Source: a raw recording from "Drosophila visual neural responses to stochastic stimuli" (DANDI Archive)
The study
The authors alter ion channel expression in single cell types of the Drosophila motion-detection circuit and ask how the timing of excitatory and inhibitory inputs sets the speed tuning of motion detection. The direction-selective T4 cells (light edges) receive excitation from Mi1 and Tm3 and inhibition from Mi4 and the amacrine cell CT1.

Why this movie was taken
It is one of many recordings made to measure the responses of identified neurons to visual stimuli. This one is from a control female fly, no manipulation listed (CT1_GC6f); others in the set have RNAi against the calcium channel cacophony in CT1. CT1 in the optic lobe of a living fly expresses GCaMP6f (grey, brighter when calcium rises; 930 nm excitation). One panel. The clip is an excerpt (raw frames 1811-2590 of 11577) from 0 to 59.69 s; 4 raw frames are averaged per movie frame, about 0.31 s apart, assuming the stated 13 Hz (the series header says 3 Hz, taken to be an error). Which stimulus was shown, and when, is not stored. Stripes or uniform flicker are probably stray stimulus light. Stored frames appear already motion-corrected, which can leave black margins and jumps; 1 px smoothing, fixed contrast, no bleaching correction. Scale and orientation unknown. The clip was not chosen for its content and may be uneventful.

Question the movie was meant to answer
Does the calcium signal in CT1 change during the clip, and if so where, when, and in separate places or all together?

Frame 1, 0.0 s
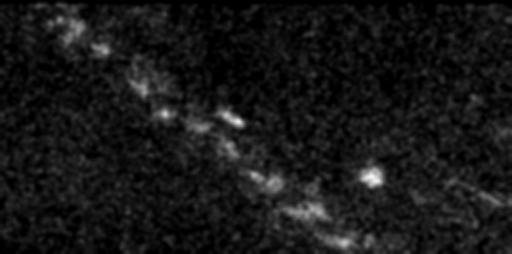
CT1 is a single GABAergic amacrine cell that serves a whole optic lobe. From other work, its neurites give each retinotopic column a terminal in medulla layer M10 and another in lobula layer Lo1, joined by processes so thin that neighbouring terminals are electrically almost isolated and can respond like separate local neurons. In M10 the terminals inhibit T4 dendrites, and the timing of that inhibition relative to Mi1 and Tm3 excitation helps set which speeds T4 prefers. Calcium entering through voltage-gated channels, including cacophony, should drive GABA release, and GCaMP6f reports that calcium. This control fly shows how the unmanipulated terminals behave.

Here the cell's terminals form an oblique chain of separate patches, some compact and one or two faintly ring-like, as expected of column-by-column arbors along one neuropil layer, probably M10, though the frame alone cannot exclude Lo1. A brighter rounded profile off the chain and a thin fibre beyond it may be a larger neurite or varicosity and a connecting process, but their identity is uncertain. Terminals differ in brightness, which could reflect calcium, indicator amount or how much of each lies in the focal plane. One frame therefore gives a starting level, not evidence of activity.

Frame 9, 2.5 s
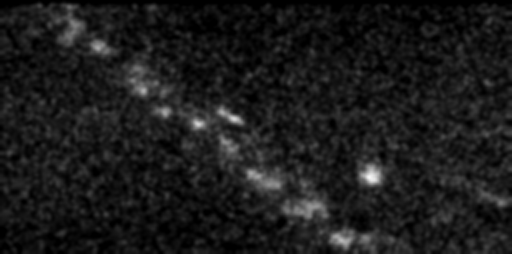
CT1 shows no clear calcium response over these 2.5 s: its terminals hold close to their starting levels, with no rise shared along the chain and no lasting rise in any one terminal that stands clear of the flicker. GCaMP6f would normally carry a sizeable calcium transient across several of these frames, yet most changes here reverse from one frame to the next, as expected from few photons and slight tissue movement.

The closest to an exception is the terminal beside the bright elongated profile, which is compact by 1.2 s and about 20% above its starting level at 1.8 s, then only about 10% above it at 2.5 s. A small local calcium rise is possible, but its outline changes too, and the thin fibre fades and reappears, so a slight focus shift explains it as well. The steady visible signal probably combines resting calcium with indicator amount. Without stimulus timing, this quiet stretch cannot separate an absent stimulus from one that missed these columns.

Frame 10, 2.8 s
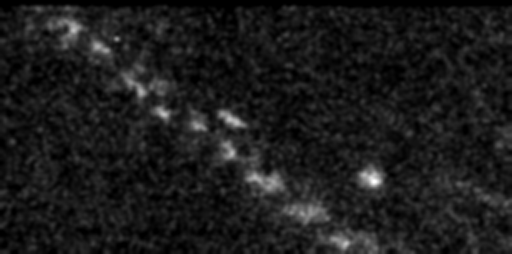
CT1's terminals brighten slightly in this one frame: eight of the nine in view gain signal, and the chain as a whole rises by about 6%. A brief input shared by many columns could do this, but the size is close to ordinary frame-to-frame flicker and the image also shifts between the two frames, so a better-centred focal plane is at least as likely.

The exception is the terminal beside the bright elongated profile, flagged earlier as a possible small local rise, which is now dimmer and more spread out. The next one along the chain tightens into a brighter, curved patch. Electrically isolated CT1 terminals could in principle behave this differently, and GCaMP6f can fall noticeably within 0.3 s. But the outlines change along with the brightness, so the focal plane is probably cutting each arbor at a slightly different level. That weakens the case for the earlier local rise. A real calcium transient should brighten a terminal without reshaping it and last for more than one frame.

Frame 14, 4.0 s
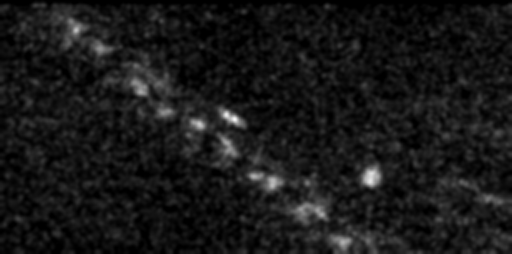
CT1's terminals stay near their resting calcium level, with no rise that spreads along the chain or lasts in one place. The nearest thing to a signal is at 3.4 s, when the terminal below the elongated profile and the near end of the next one along both have a brighter core. Neighbouring columns could share a brief input, but by 3.7 s both cores have faded, and by 4.0 s the first terminal is a thin, branched streak. A changing slice through a fine arbor, plus photon noise, explains this at least as well as calcium.

The terminal flagged earlier is compact again, so its change was reversible, which further weakens the case for a lasting local rise. The elongated profile now shows two joined bright spots, so it is probably a pair of varicosities on one neurite, or two terminals lying close together, rather than one swelling.

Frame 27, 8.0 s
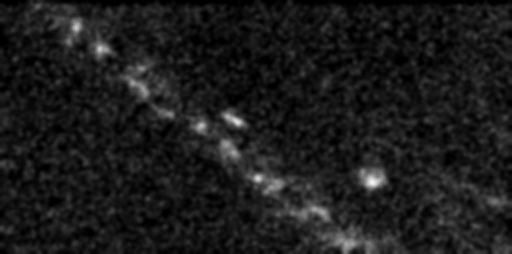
CT1 still shows no sustained calcium response. Over these 4 s each terminal keeps its place and roughly its starting brightness, and no rise travels along the chain or appears in all columns together.

The clearest change is a one-frame dip: at 7.4 s the terminal below the elongated profile loses about a quarter of its signal and the next two along lose about a tenth, then they largely recover by 8.0 s. The terminal beside the profile looks more diffuse but its total signal does not fall. Neighbouring columns losing a shared input could briefly lower calcium this way. However, the chain as a whole changes by less than a tenth, within ordinary flicker, and the terminals return with altered outlines while the separate rounded profile stays bright, so a small tilt or shift of the focal plane is at least as likely.

At 8.0 s a faint strand seems to link two terminals further up the chain, possibly a connecting neurite entering the plane. The elongated profile looks mostly like a single rod here. Photon noise can hide the gap between two close spots, so this does not settle whether it is one neurite or a pair of varicosities.

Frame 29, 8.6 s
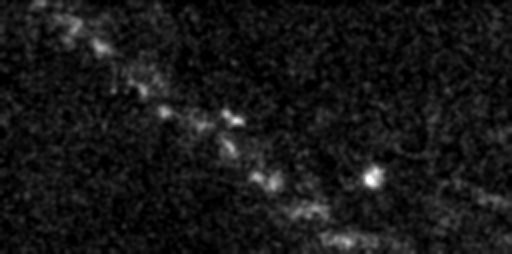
CT1's chain of terminals again shows no shared calcium rise; if anything it fades by up to a tenth. The one candidate for a rise lies off the chain, where the rounded profile brightens by about a tenth by 8.6 s while neighbouring terminals stay level or dim. If it is a larger neurite or varicosity of CT1, calcium could rise there alone, since thin processes isolate the cell's compartments. However, the profile also tightens as it brightens, losing its dim upper rim and ending as a smaller body with a brighter core.

A faint, curved fibre appears near it at 8.6 s, and the terminal beside the elongated profile becomes diffuse. Together these suggest the focal plane has moved to a slightly different depth, which is the likelier cause unless the brightening lasts.

The strand suggested at 8.0 s has gone, leaving a compact spot, so a connecting neurite there remains unproven. The elongated profile again resolves into two spots, which favours a pair of close varicosities.

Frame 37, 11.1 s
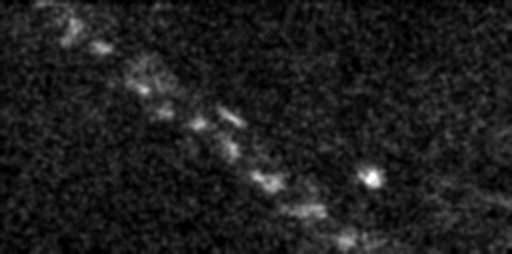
CT1's chain dips slightly around 8.9 s, stays near its usual level, then brightens together in the last frame: between 10.8 and 11.1 s eight of the nine terminals in view gain signal and the chain rises by about 8%. A shared calcium rise could begin this way, but this step is not much larger than the usual flicker, so it needs to last to count. The terminal beside the elongated profile gathers from a diffuse patch into a compact spot by 9.5 s and mostly stays so. Its neighbour below goes from a streak to a rounded patch, blurs at 10.8 s, then partly re-forms. Such unmatched reshaping suggests small focal shifts through fine arbors.

The rounded profile stays bright, with only small flicker, and regains a dim rim by 11.1 s. A brief GCaMP6f transient should have decayed visibly by now, so its steady signal fits a thick, indicator-rich neurite or varicosity, though a sustained calcium rise remains possible. The elongated profile alternates between two spots and a thin rod, so whether it is a pair of varicosities or one neurite remains unresolved.

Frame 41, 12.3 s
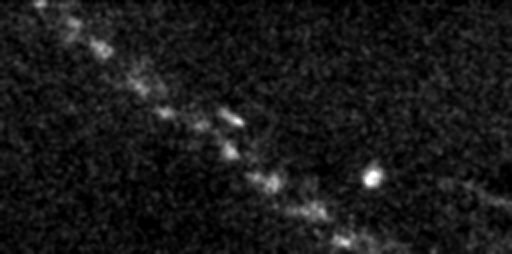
CT1's terminals brighten together briefly: the chain is about 11% above its usual level at 11.4 s, most strongly in two of the lower terminals and one further up, and has fallen back by 11.7 s. Seen in two successive frames and many columns, this could be a small shared calcium rise, but it is brief, and the image moves slightly over the same frames, so better focus could also explain it.

The terminal beside the elongated profile does not join in and fades into a diffuse patch by 12.3 s, while its neighbour below tightens into a compact spot. Opposite changes could reflect separate local inputs, but both terminals have reshaped this way before, so small focal shifts remain the likelier cause.

The next terminal along separates into two bright lobes at 11.4-11.7 s, then partly merges again. Two branches of one columnar arbor, cut at slightly different depths, would probably look like this. The thin fibre beyond the rounded profile is easier to follow from 11.4 s onward, which supports a real neurite. The rounded profile stays bright, more than 3 s after its apparent rise, again favouring steady signal over a brief transient.

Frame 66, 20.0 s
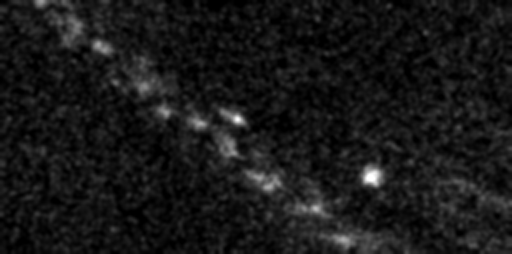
CT1's terminals show no lasting change, but at 16.0 s most of them are brighter together: the chain is about 12% above its usual level in this one frame, mainly in its upper half and in the second and third terminals below the elongated profile. It is nearly back to normal by 16.3 s. A brief input shared by several columns could do this, and GCaMP6f would blur a short transient over few frames here, but a single frame is weak evidence, and the focal plane may simply have passed through more of each arbor.

In the second terminal below the profile, two bright cores stand out at 16.0 s; one is still visible at 17.5 s, and by 18.8 s the patch is even and dimmer. These two lobes appeared at 11.4-11.7 s too, so a changing slice through the same branches probably explains their shape.

The chain then sags slightly around 18-19 s. The rounded profile broadens as its core dims at 17.5-18.8 s, then tightens and brightens by 20.0 s. Its altered outline points to focus, and makes its earlier brightening less likely to be calcium.

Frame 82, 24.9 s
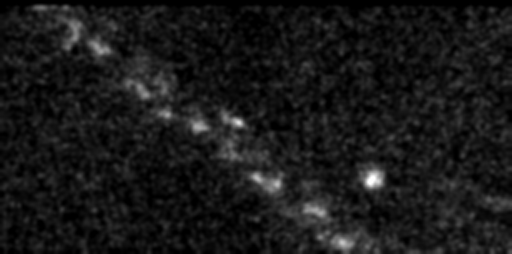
CT1's chain shows at most a slight shared rise, about 8% at 21.8-22.2 s and mainly in its upper terminals, with no brightening that passes from one column to the next. The best local candidate is again the second terminal below the elongated profile. It reaches its highest signal so far at 23.4 s, about a quarter above its usual level, and has fallen back by 24.0 s. A brief GCaMP6f transient in one branch would fit that time course, but the whole image is displaced in just that frame, and neighbouring terminals brighten a little too, so movement is the likelier cause.

By 24.9 s the terminal just below the elongated profile has become diffuse, while the third one down has tightened from a broad patch into a short bar. A dark margin from motion correction appears at 24.0-24.9 s, so the brain has moved, which favours a changed slice through these arbors over opposite calcium changes. The rounded profile stays bright, as expected of steady indicator signal.

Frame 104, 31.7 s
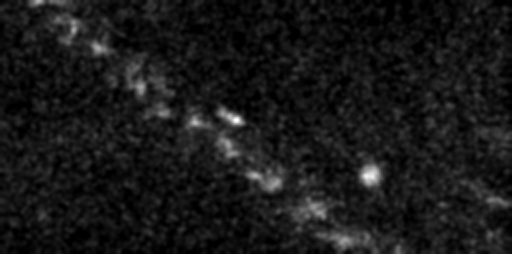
CT1's terminals dim together at 28.9 s: the chain falls to about 83% of its usual level, more in its lower half (about 15-30%) than in its upper half, and is back by 29.5 s. This is the largest shared change so far. It could be a brief calcium fall in many columns at once. CT1 terminals can signal by decrease, since in the lobula their calcium falls to light bars where dark bars excite them [PMC8371135]. The outlines mostly survive the dimming and the sideways shift is small, but the rounded profile dims by about 10% in the same frames, so a brief loss of focus is not excluded.

The terminal beside the elongated profile, dimmed since 28.0 s, is slower to recover and is bright again only by 31.7 s. The second terminal below the profile shows two lobes around the dip, then evens out; these are probably fixed branches of one arbor. The third goes from a short bar to an angular streak to a diffuse patch.

The rounded profile is brightest at 26.2-27.1 s, then its core softens. This could be a small calcium fall, but defocus is likelier.

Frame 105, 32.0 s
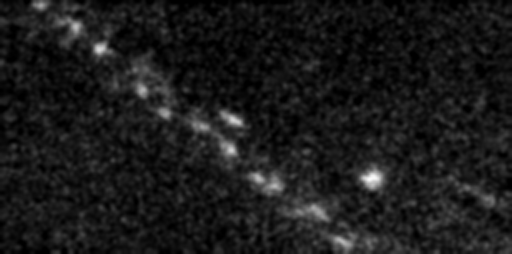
CT1's terminals do not show a calcium rise that can be separated from movement, although several sharpen together over this 0.3 s. The terminal just below the elongated profile gathers into a brighter, compact spot, two further up the chain tighten, and the second below the profile parts again into its two lobes. The third regains the angular streak it had shown before. A brief input shared by several columns could raise GCaMP6f signal this fast, but the terminal beside the elongated profile loses its bright core and flattens, and the chain and rounded profile shift slightly together. A small movement that brings finer branches into focus is likelier, unless the brightening lasts.

The rounded profile's core is bright again, which weakens the small calcium fall I left open at 31.7 s and favours defocus. The thin fibre beyond it can also be followed further now, again as expected if the plane has shifted.

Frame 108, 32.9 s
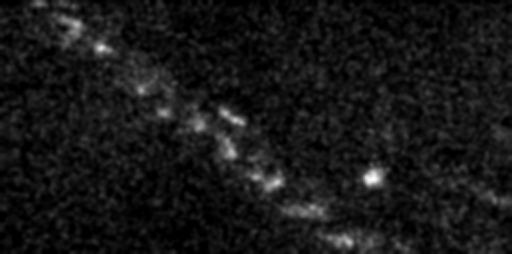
CT1's terminals ease back to their usual level by 32.9 s, so the joint brightening at 32.0 s lasted about 0.9 s, with the chain 5-8% above normal until 32.6 s. GCaMP6f could rise and decay in this time after a very brief shared input, so calcium is not excluded, but the rise is small and the terminals reshape as they fade, which again favours movement. The terminal just below the elongated profile loses its compact core by 32.3 s and is a longer, uneven patch by 32.9 s.

The third terminal below the profile shows this best: its angular streak flattens by 32.6 s into a broad, even bar, which is dimmer by 32.9 s. In the second, the near lobe fades while the far lobe stays bright. Near the upper end of the chain, one terminal opens into a hook at 32.6 s, probably curved branches of its arbor entering the plane. The rounded profile keeps a bright core. CT1 therefore shows neither a sustained shared response nor a clear local one.

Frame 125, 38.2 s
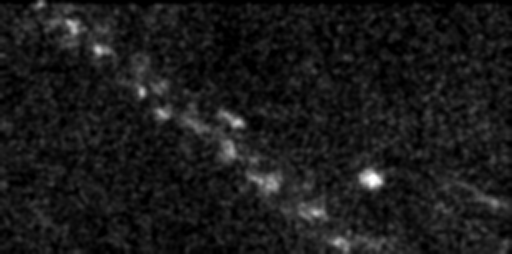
CT1's terminals brighten together at 33.8-34.5 s: the chain climbs from its usual level to about 14% above it at 34.2 s and is back by 35.1 s. This is the largest shared rise so far, strongest in the upper terminals (up to 40% in the uppermost), while several lower ones gain little. A brief, uneven input to many columns would give a calcium rise of this length. However, the rounded profile also brightens by about 10%, and the image drifts sideways as the rise fades, so a better-centred focal plane is possible too.

The third terminal below the elongated profile concentrates into a brighter core at 35.7 s and is diffuse by 36.3 s, but its total signal does not rise, so a different slice through its branches explains it. The terminal beside the profile tightens at 35.7 s, then becomes a slanting streak that reaches toward the terminal below at 36.3 s and, more faintly, at 38.2 s. This may be a fine neurite joining neighbouring columns, or just overlapping branches. The rounded profile stays bright.

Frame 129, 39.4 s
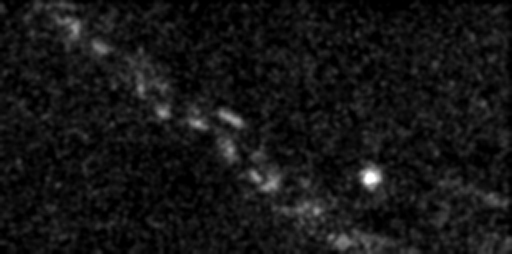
CT1's terminals begin to dim along the whole chain: from 38.5 to 39.4 s its signal falls by about 17%, and every terminal in view ends below its usual level, by between 7% and nearly 30%. No rise appears anywhere in the chain. A shared fall in calcium, as when many columns lose excitation or receive a non-preferred contrast, could do this in under a second. The third terminal below the elongated profile loses its compact core and ends as a dim, grainy patch, and two near the upper end of the chain lose their bright cores. The terminal beside the profile gathers from a streak into a compact spot and the second below divides again into its two familiar lobes, but neither gains total signal. That reshaping favours a changed slice through the arbors, though dimming in every column does not need one.

The compact spot no longer reaches toward the terminal below, so the joining neurite suggested at 38.2 s gains no support.

The rounded profile does not dim. It becomes rounder, with a fuller bright core by 38.8 s, and saturates the display, which could hide a modest rise.

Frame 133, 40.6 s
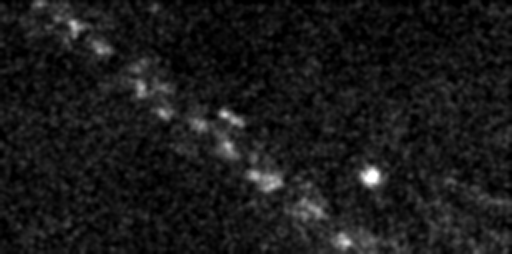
CT1's terminals reach a deep shared minimum and recover: at 39.7 s the chain is at about three quarters of its usual level, the lowest so far, with eight of its nine terminals clearly dimmer. It passes 89% at 40.3 s and is back by 40.6 s. Counting its onset after 38.5 s, the dip lasts about 2 s, far longer and deeper than the flicker. The rounded profile keeps its level, then rises to about 25% above it at 40.3 s.

A shared calcium decrease confined to the columnar terminals would fit, since CT1 terminals can respond with decreases [PMC8371135] and the thicker, off-chain profile need not follow. But the terminals also change outline, and a move of the focal plane could dim the thin layer while centring on the thick profile. This movie alone cannot decide.

The recovery is uneven. The terminal beside the elongated profile gathers into a bright spot at 40.3 s, while the one below goes from a forked streak, probably fine branches of its arbor, to a compact core. The elongated profile, itself 10-20% dimmer early in the dip, is brighter at its lower end from 39.7 to 40.3 s, then at its upper end. That modestly favours two varicosities, though a tilting plane would look similar.

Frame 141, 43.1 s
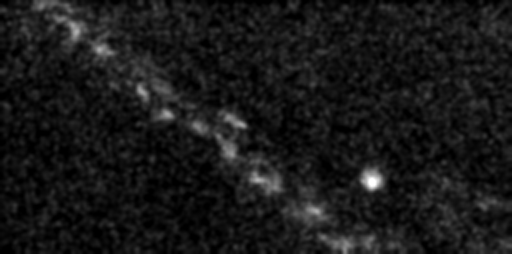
CT1's chain settles slightly above its usual level after the dip, reaching about 11% above it at 41.8 s with no terminal below normal, and is level again by 42.5 s. This could be a weak rebound of calcium after a shared fall, but it is brief and comes as the image shifts, so it may be focus. No brightening passes from column to column.

Locally, the third terminal below the elongated profile gains a bright core at 40.9 s and is diffuse by 41.5 s. GCaMP6f could follow a brief input to one column that quickly, but the core fills only part of the arbor, and the terminal later becomes a thin streak (42.8 s) and then a small core, so shifting focus through its branches is likelier. In the second terminal, the far lobe brightens at 41.5 s but is dim by 43.1 s, when the arbor looks more open.

The rounded profile supports movement: it turns from round to nearly triangular by 41.8 s and is round again by 42.8 s while staying bright. Calcium would not reshape a neurite this way, so tissue motion is probably distorting the image.

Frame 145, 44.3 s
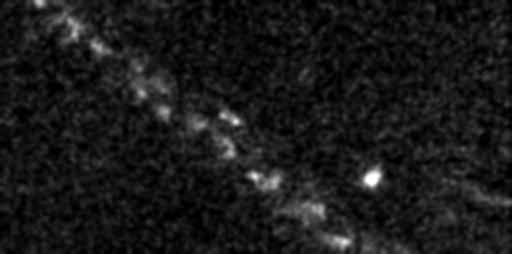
CT1's chain lifts slightly and together, to about 10% above its usual level at 44.0 s and 7% at 44.3 s, with no brightening that passes from column to column. A weak shared calcium rise is possible, but it is only a little above the flicker, so I would not count it alone. The second terminal below the elongated profile goes from an open, partly ring-like outline to its two familiar lobes by 43.4 s and keeps them. Its far lobe is bright at 43.4 s, dimmer at 43.7 s and bright again at 44.0 s, and the near lobe leads at 44.3 s. Separate calcium signals in two branches could alternate like this, but the swings are no larger than the frame-to-frame flicker, and the lost ring suggests a shifted plane.

The third terminal loses its core by 43.7 s and stays diffuse, while the terminal beyond it keeps a compact one. The thin fibre returns from 43.4 s, as expected if the plane has moved. The elongated profile brightens at its lower end at 43.7 s and shows two spots at 44.3 s. Their return modestly favours paired varicosities, but the one-frame brightening is not a convincing transient.

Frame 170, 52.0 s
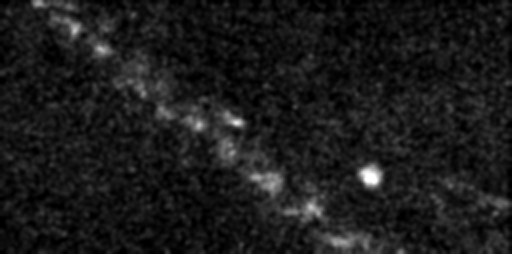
CT1's terminals go through another shared fall: from 48.6 to 51.1 s the chain runs 5-16% below its usual level, with low points at 48.9 and 50.5 s and a partial recovery between, and is back by 52.0 s. At each low point at least eight of the nine terminals are dimmer by a tenth or more, while the rounded profile stays above its usual level. A calcium decrease shared by the columns would look like this, and so would a focal plane drifting off the thin layer of terminals.

The third terminal below the elongated profile shows the change well. It thins to a dim bar at 49.5 s, then recovers to a small, bright, branched core with a thin tail by 52.0 s. The change from broad patch to branched core suggests a different slice through the same arbor, so focus contributes at least in part. The second terminal loses its bright near lobe by 45.5 s and stays a more even patch.

The rounded profile is notched at 45.5 and 49.5 s but full and bright at 48.0 and 50.8 s, which favours movement over calcium there. The elongated profile looks mostly like a single rod from 45.5 s, so whether it is a pair of varicosities stays open.

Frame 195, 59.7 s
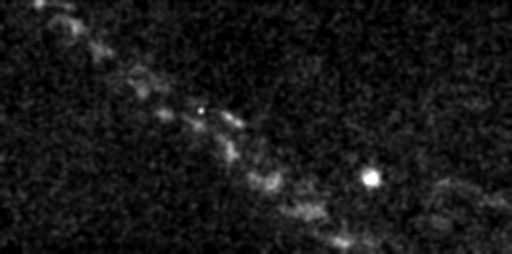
CT1 ends the clip with most terminals near their usual level and no further large shared change. Two terminals in the upper chain are now 15-20% dimmer than earlier, while the rounded profile is about 15% brighter than at the start. Opposite slow trends fit a gradual change of depth or tilt, though a slow calcium rise in the rounded profile is possible. The third terminal below the elongated profile goes from a branched core to a small ring at 53.2 s, an upright branched shape at 56.0 s and an even, dimmer bar by 59.7 s. The second again shows its two lobes. Shifting focus through fixed branches explains this better than calcium.

The pinpoint above the terminal beside the elongated profile at 59.7 s is much smaller than any terminal and is probably detector noise.

Over the whole minute, CT1's signal does change, and mainly in all columns together: a deep dip at 39.7 s, shallower ones near 28.9 and 48.6-51.1 s, and a rise at 34.2 s. The low points, with two faint earlier ones near 8.9 and 18.8 s, come about 10 s apart. A stimulus cycle could cause that, but focal movement is not excluded, and no single terminal shows a convincing response of its own.

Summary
CT1 is one GABAergic amacrine cell serving a whole optic lobe, with one terminal per column in M10 and Lo1 and connecting fibres in the second optic chiasm [PMC6338461, PMC6797552]. From other work, its terminals are electrically almost isolated; in M10 they inhibit T4. Calcium entry should drive GABA release, and GCaMP6f reports that calcium.

Here a chain of terminals, probably in M10, keeps its arrangement for the whole minute, but its brightness is not constant. The whole chain dips to about 75% of its usual level at 39.7 s, over about 2 s, and less deeply at 28.9 s (83%) and 48.6-51.1 s (84-95%). It rises together by about 14% at 34.2 s, and by about 10% for a frame or two at 11.4 and 16.0 s. The rounded profile off the chain keeps its level in the dips at 39.7 and 50 s, and slowly brightens by about 15% over the clip while two upper terminals fade. Individual terminals also gather, split and blur, mostly from small focal movements and photon noise.

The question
Yes, the signal changes, and mainly all together. The clearest event is the dip at 39.7 s, in at least eight of nine terminals; its low point is about five times the usual spread below the typical level. The low points near 8.9, 18.8, 28.9, 39.7 and 50 s come about 10 s apart, the first two faint. Some other recordings in the set, including one from a cacophony-RNAi fly, vary on a similar cycle, which would fit a repeating stimulus; the rhythm rests largely on the three later dips here, so it is suggestive. Whether these changes are calcium is unresolved. CT1 terminals can respond by decrease, as in the lobula [PMC8371135], and the background and sideways position do not follow the cycle. But outlines shift during the deepest dip, and a move in depth could dim a thin layer while sparing a thick profile. I found no convincing response in any single terminal: the candidate at 23.4 s coincides with an image jump, and those at 35.7 and 40.3 s are changes of shape. A brief rise of 20-30% in one terminal would usually be lost in the noise.

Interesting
1. The shared dips may be a chain-wide calcium decrease that would relieve T4 from inhibition in many columns at once (low to moderate confidence; focus is the main rival). A co-expressed calcium-insensitive red marker would separate the two, and the stimulus record would show whether the roughly 10 s spacing matches its cycle.

2. The second terminal below the elongated profile repeatedly shows two lobes (11.4, 28.3, 32.0, 39.4 s). They are probably fixed branches of one arbor (moderate confidence), though two adjoining terminals are possible. A fast volume scan with a structural marker and single-column stimuli could tell whether they carry separate calcium signals.

3. The rounded profile outshines the terminals throughout. Similar bright profiles lie beside the chain in other control flies, so it may be a thick CT1 fibre near the chiasm (moderate confidence; its link to the chain is not visible). Its slow brightening could be calcium or a drift in depth. A z-stack traced against the connectome would identify it, and timed stimuli would show whether its calcium follows the terminals.

